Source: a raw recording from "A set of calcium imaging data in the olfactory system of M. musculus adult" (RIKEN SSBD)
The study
In vivo two-photon GCaMP imaging at several levels of the adult mouse olfactory system, comparing activity during nasal airflow with activity during odors at several dilutions.

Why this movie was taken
It is one trial of many; a related series uses amyl acetate. Here the stimulus is an increase in nasal airflow (rates unknown) under artificial sniffing, about one cycle per 0.6 s (inferred). The strip crosses olfactory bulb glomeruli; the signal is inferred to come from mitral/tufted cell dendrites. GCaMP variant and genotype are not given. Both panels show the same 505 x 24 µm strip (0.66 µm per pixel, enlarged 3x). Top, gray: fluorescence, lightly smoothed. Bottom: dF/F against the mean of 36-41 s, 4 µm blur: black no change, red +30%, yellow +80%, white +150% or more, blue -25%, cyan -50%. 253 frames, 0.111 s apart, each the mean of 3 scans, cover 36.0-63.9 s of a 70 s recording, giving five to six frames per sniff. Stimulus times are not recorded; onset near 43 s is inferred from other sampled trials, and the end is unknown. No breathing trace, motion correction or bleaching correction; detector offset was not subtracted.

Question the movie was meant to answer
Does glomerular calcium signal change when nasal airflow is increased, and if so where along the strip, when, and in which direction?

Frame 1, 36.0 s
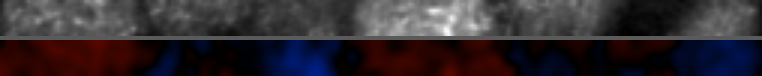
The strip crosses a row of olfactory bulb glomeruli, the neuropil balls where axons of sensory neurons expressing one odorant receptor synapse onto the apical dendritic tufts of mitral and tufted cells. GCaMP, probably in those tufts, brightens when calcium enters during synaptic drive and spiking. Local periglomerular and short-axon cells can inhibit the tufts and the sensory terminals, so a glomerulus can also dim. In other work, many olfactory sensory neurons respond to mechanical pressure as well as odor, so stronger airflow alone may excite some glomeruli and, through inhibition, suppress others. This trial tests that.

The bulb is now in its baseline period, before the inferred airflow increase, with artificial sniffing presumably continuing. Mottled patches of dendritic neuropil are separated by dimmer borders, and one glomerulus is brightest, from higher GCaMP expression, resting calcium or both. A nearly dark gap near one end may be a vessel or unlabelled tissue. Activity is already uneven: the brightest glomerulus and the large one at the far end sit modestly above their own baseline means, while the dim neighbor of the brightest and the glomerulus beyond the gap sit below. These patch-sized differences probably reflect glomeruli at different phases of the sniff cycle, but one frame cannot exclude slow drift or noise.

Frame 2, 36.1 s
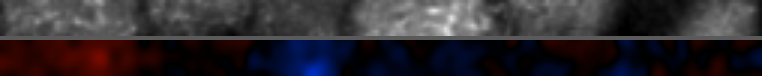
The glomeruli keep fluctuating independently during baseline, with no sign yet of a shared response to airflow. Within one frame, about a fifth of a sniff, the brightest glomerulus slips from modestly above its baseline to near or slightly below it, while the one beyond the dark gap recovers from below baseline to about its mean. The large far-end glomerulus stays raised and the brightest one's dim neighbor stays low.

Opposite shifts in different glomeruli argue against a strip-wide cause such as laser drift or bleaching, and the speed makes slow drift unlikely for the two that changed. Probably sniff-locked receptor input reaches each glomerulus at its own phase, so calcium is clearing from some tufts while it rises in others. The neuropil shows no appreciable sideways shift and these swings are well above the 1-2% flicker of quiet regions, so movement or noise is an unlikely cause, although a slight focus change is not excluded. Only repetition at about 0.6 s would establish sniff locking.

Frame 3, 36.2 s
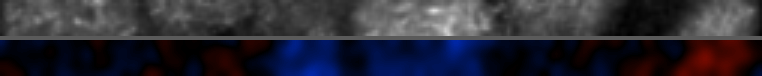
The glomeruli continue to diverge during baseline, well before the inferred airflow increase. The one beyond the dark gap has climbed from below its mean, through it, to modestly above over three frames, while the brightest has gone the other way and now sits below its mean across most of its width. Steady opposite trends over about 0.2 s, a third of a sniff, are less likely to be single-frame noise. They fit tufts at different sniff phases: probably receptor input is driving calcium into one set while calcium clears from the other, perhaps helped by periglomerular inhibition.

The large far-end glomerulus, raised until now, drops to about its mean in one frame. It starts falling one frame after the brightest did, so it may be clearing calcium from the same sniff with a short delay, though a single drop cannot show this. The brightest glomerulus's dim neighbor stays low for a third frame. Less than half a sniff has elapsed, so rhythmicity remains unproven.

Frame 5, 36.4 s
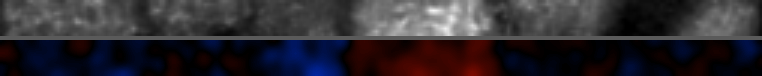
The brightest glomerulus has gone through a fall and a recovery, which supports a sniff-locked rhythm. Its calcium signal was lowest at 36.2 s, about halfway back to its mean one frame later, and is now modestly above it across the whole glomerulus, with sharp limits at its borders. From raised to raised took about 0.44 s, roughly what one 0.6 s sniff would allow, though a single cycle is not proof. Probably a new inhalation is driving receptor input onto these tufts.

The large far-end glomerulus goes through the same fall one frame later: it was lowest at 36.3 s, about 8% below its mean, and is recovering, so its tufts probably follow the same sniff with a delay of about 0.1 s. The glomerulus beyond the dark gap runs out of step: its signal peaked at 36.2 s, weakened, and is now near its mean as calcium clears. A delay in receptor input or local inhibition could set these offsets. The brightest one's dim neighbor has stayed low for five frames, so it is following something slower than this cycle.

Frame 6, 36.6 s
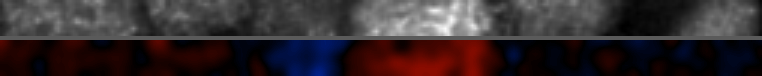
The brightest glomerulus's tufts are still loading with calcium. Their signal has climbed since the low at 36.2 s and now averages about 11% above the mean, higher than at 36.4 s and reaching 15% in places. The climb of about 0.3 s, roughly half a sniff, suits GCaMP summing a burst of receptor input and mitral/tufted spiking, probably from one inhalation. Brightening inside the same neuropil texture, with no obvious displacement, makes tissue movement a less likely cause.

The large far-end glomerulus keeps climbing from its low at 36.3 s and now edges above its mean, again trailing the brightest. The patch beside it is also slightly raised, but by an amount near the noise. The glomerulus beyond the dark gap stays near or slightly below its mean, so input is not uniform.

The brightest one's dim neighbor has been low for six frames, nearly a full sniff, so the first note's sniff-phase explanation looks unlikely for it. It stayed low even while the brightest glomerulus dipped, so slow inhibition or baseline drift is more plausible.

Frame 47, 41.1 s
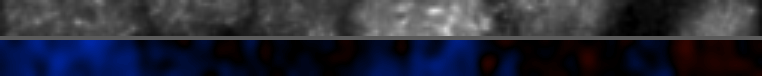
The bulb is still in its baseline state: the glomeruli keep rising and falling around much the same levels, with no sustained response before the inferred airflow increase near 43 s. The brightest glomerulus has now peaked about every 0.6 s through eight cycles, which makes sniff-locked drive very likely. In the latest cycle it went from below its mean to about 9% above at 40.8 s, then fell below again by 41.0 s. The large far-end glomerulus followed one frame later and is now clearly low, while the one beyond the dark gap ran opposite, lowest as the brightest peaked and now slightly raised. The regular 0.1 s lag and the opposition probably reflect receptor input or inhibition timed differently in each glomerulus. The tissue barely moves with the sniff, so rhythmic movement is an unlikely cause.

The brightest one's dim neighbor does not simply recover. From its early low it rises to about 9% above its mean at 38.0 s and 10% at 39.7 s, then settles near the mean, without the 0.6 s rhythm. These irregular swings, lasting a second or so, look like spontaneous activity in that glomerulus or slow changes in inhibition, and drift alone would not produce them.

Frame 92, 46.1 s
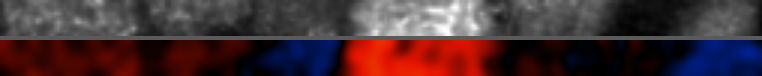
The bulb switched into a new state at about 43.5 s, close to the inferred airflow increase, with some glomeruli excited and others suppressed. Within one sniff the brightest glomerulus jumped from near its mean to almost 50% above it. The large far-end one reached about 35% one frame later and the patch beside it about 20% a frame after that, while the one beyond the dark gap began to fall. This order keeps the short lag of the baseline rhythm. Probably each inhalation now drives stronger receptor input.

The brightest glomerulus still follows the sniff, with larger swings. It peaked near 55% at 44.3 s and is already declining, from 40% at 45.5 s to about 13% at 45.9 s before climbing again, so even its trough stays raised as calcium fails to clear between sniffs. The large far-end one now reaches about 26% but returns almost to baseline, and the patch reaches only 15%. Receptor adaptation or growing inhibition could explain these declines.

The glomerulus beyond the dark gap stays about 10% below its mean all cycle, probably through inhibition or reduced input. The one between the brightest and the gap changes by only a few percent, so recruitment is selective. The dim neighbor slips slightly below its mean, but it was low at 36 s too, so linking that to airflow is less secure. Opposite, glomerulus-bounded changes argue against bleaching.

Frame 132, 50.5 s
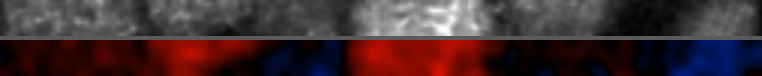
The airflow response has persisted for several seconds but is shrinking at different rates in different glomeruli. The brightest fell to a lower level by about 46.5 s and has since held it: each sniff takes it from a trough of 5-12% to a peak of 25-34%, most recently from 6% at 50.1 s to 29% at 50.4 s. The large far-end glomerulus has kept weakening. Its peaks drop from 22% at 46.3 s to between 6 and 12% near 50 s, and its troughs now dip below its mean. Receptor adaptation or growing inhibition could explain both declines. The patch beside it stays raised, with irregular peaks between about 6 and 18% and no steady gain or loss, so its tufts keep a weak, variable drive.

The glomerulus beyond the dark gap stays below baseline except for a brief return at 48.2-48.4 s, which makes its suppression look sustained. The brightest one's dim neighbor makes irregular swings, up to about 9% at 48.0 s, down to -9% at 49.8 s and up again to 5% at 50.2 s. The last fall comes as the brightest peaks, but the swings do not keep the 0.6 s rhythm, so sniff-locked inhibition is not supported there.

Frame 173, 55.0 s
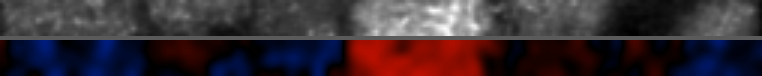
The airflow response now differs between glomeruli in how well it lasts. The brightest still loads and clears calcium each sniff. Its peaks stayed near 30% until about 53.4 s but have slipped a little since, to 22% at 54.6 s, with a trough near 3% at 54.8 s and a return to about 19% by 55.0 s. Its drive therefore largely settled after the early decline and is only now weakening slightly.

The large far-end glomerulus has lost most of its gain: it barely exceeds baseline at its peak and spends most of the sniff below. Receptor adaptation or lateral inhibition could explain this, though uncorrected bleaching may contribute. The patch beside it still peaks about one frame after the brightest, but more weakly, at about 11%.

Beyond the dark gap, suppression is incomplete: calcium returns briefly to about baseline at 51.8 s and again at 54.8-54.9 s, while the brightest is lowest, then falls again. This suggests phasic inhibition rather than a steady lifting of it. The brightest's dim neighbor rose to about 8% near 53.2 s and is now slightly below its mean, again without the sniff rhythm, so it seems to follow its own slow activity.

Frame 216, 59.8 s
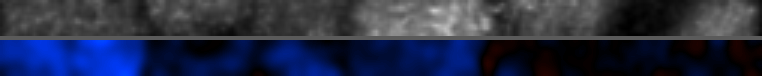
The airflow-evoked state ended abruptly at about 56.0 s, although sniff modulation remains. The brightest glomerulus's peak fell from about 28% at 55.2 s to 14% at 55.7 s, and it was below baseline by 56.0 s. The large far-end one dropped to about -15% in the same sniff, while the one beyond the dark gap rose from -10% to slightly above its mean. Simultaneous loss of excitation and release of suppression is unlike gradual adaptation and suggests that airflow fell back then.

The brightest glomerulus has overshot into an after-suppression and now swings between about -5 and -16%. The large far-end one is lower still, lowest at -23% near 57.9 s and now between -10 and -21%. Their sniff swings are also smaller than before the airflow increase, so their drive is probably reduced as well as their resting level. Adapted receptor terminals, lingering inhibition or reduced mitral/tufted excitability could explain this. Bleaching may contribute, but near-baseline signal in the glomeruli on either side of the gap argues against a uniform loss.

The patch beside the far-end one outlasted the others, still raised at 56.2 s, and is now near baseline with small sniff peaks of about 4%. The brightest's dim neighbor rose to 7% at 55.5 s and has since sunk to about -9%, another slow swing, probably of local activity or inhibition.

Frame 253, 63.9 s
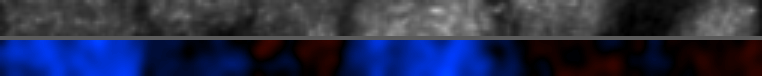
The bulb has not returned to its starting state: the strongly driven glomeruli remain depressed while others are released. Over this sniff, calcium in the brightest glomerulus falls from about -12% to -19% at 63.8 s, slightly deeper than near 59.6 s. The large far-end one recovers from about -20% to -9% at 63.6-63.7 s, then drops again, so sniff-locked input probably persists on a lowered level. Lasting inhibition, receptor adaptation or reduced excitability could explain this, with bleaching perhaps contributing.

Beyond the dark gap, tufts hover around their mean and are modestly raised as the brightest reaches its low, resembling the baseline opposition. The brightest one's dim neighbor stayed low until about 62.5 s, then rose to about 13% at 63.2 s before settling near its mean. It made similar irregular swings during baseline and the response, so this looks like its own intermittent activity rather than a delayed effect of airflow. Opposite shifts in adjacent glomeruli rule out uniform bleaching as the whole cause. The airflow decrease near 56.0 s remains an inference.

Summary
Sensory axons excite mitral/tufted dendrites in each glomerulus, while local interneurons can suppress them; GCaMP, inferred to be in those dendrites, reports the balance. From 36 to about 43.5 s the glomeruli rose and fell around their means. The brightest and the large far-end one repeated every 0.60 s, the far-end one 0.1 s later, and the one beyond the dark gap ran nearly opposite, as expected of sniff-locked drive.

At about 43.5 s the brightest glomerulus jumped, reaching about 55% by 44.3 s. The far-end one rose to about 35% and the patch beside it to about 20% within the same sniff, while the glomerulus beyond the gap fell by about 10%. The brightest dropped within 3 s to swings between about 5 and 33% and largely held them to 55 s. The far-end one faded to oscillation near baseline by about 49 s. The patch stayed weakly raised.

At about 56.0 s the response ended within a sniff: the brightest and far-end glomeruli fell below baseline as the one beyond the gap was released. The far-end one was lowest near 58 s and recovered only partly; both remained depressed at 63.9 s.

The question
Largely answered for this trial. Glomerular calcium changes with place, time and direction. The brightest glomerulus is raised for about 12 s (43.6-55.8 s), the far-end one strongly but briefly (43.7 to about 49 s), and the patch beside it at once but weakly. The one beyond the gap is suppressed, with brief returns to baseline. The glomerulus between the brightest and the gap changes by only a few percent, and the dim neighbor's slow swings occur with or without airflow. Sizes are lower limits because detector offset remains.

Abrupt steps about 12.5 s apart suggest airflow on and off, though neither time was recorded. An amyl acetate trial of the same strip changes over nearly the same window in a different pattern: the brightest and far-end glomeruli are suppressed, and the dim neighbor and the glomerulus next to the gap are excited. Traces of that odor are therefore a poor explanation here. In other work, odorless airflow drives receptor neurons partly through mechanosensation (PMC7378796), but one trial cannot separate this from other odors carried in the air. Tissue movement was negligible in the imaging plane.

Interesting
1. Excited glomeruli undershoot after the presumed offset. They drop within a sniff, and their sniff swings shrink to about two thirds of baseline. In the amyl acetate trial the same glomeruli end near baseline, so bleaching alone is unlikely. Peripheral adaptation, which explains glomerular habituation to odor in other work (PMC4585128), presynaptic inhibition of receptor axons (known from GABA-B and D2 receptors, PMC7304284) or reduced mitral/tufted excitability could explain it. Confidence: high for the drop, low for the mechanism. Test: record receptor-axon calcium and block GABA-B receptors.

2. Neighboring glomeruli adapt differently. The far-end one loses its gain with a time constant of about 3 s, while the brightest drops in about 1 s to a reduced but steady response. This could reflect receptor type or local inhibition. Confidence: moderate. Test: repeat trials, comparing receptor-axon and dendritic signals at graded flow rates.

3. The glomerulus beyond the gap runs opposite to the brightest at baseline, is suppressed during the response and is released at its end. Lateral inhibition could link them, though in other work most mitral/tufted cells are inhibited by only a handful of surrounding glomeruli (PMC6367436), and delayed receptor input could also set the phase. Confidence: high for the opposition, low for inhibition. Test: align frames to a breathing trace and silence periglomerular or short-axon cells.

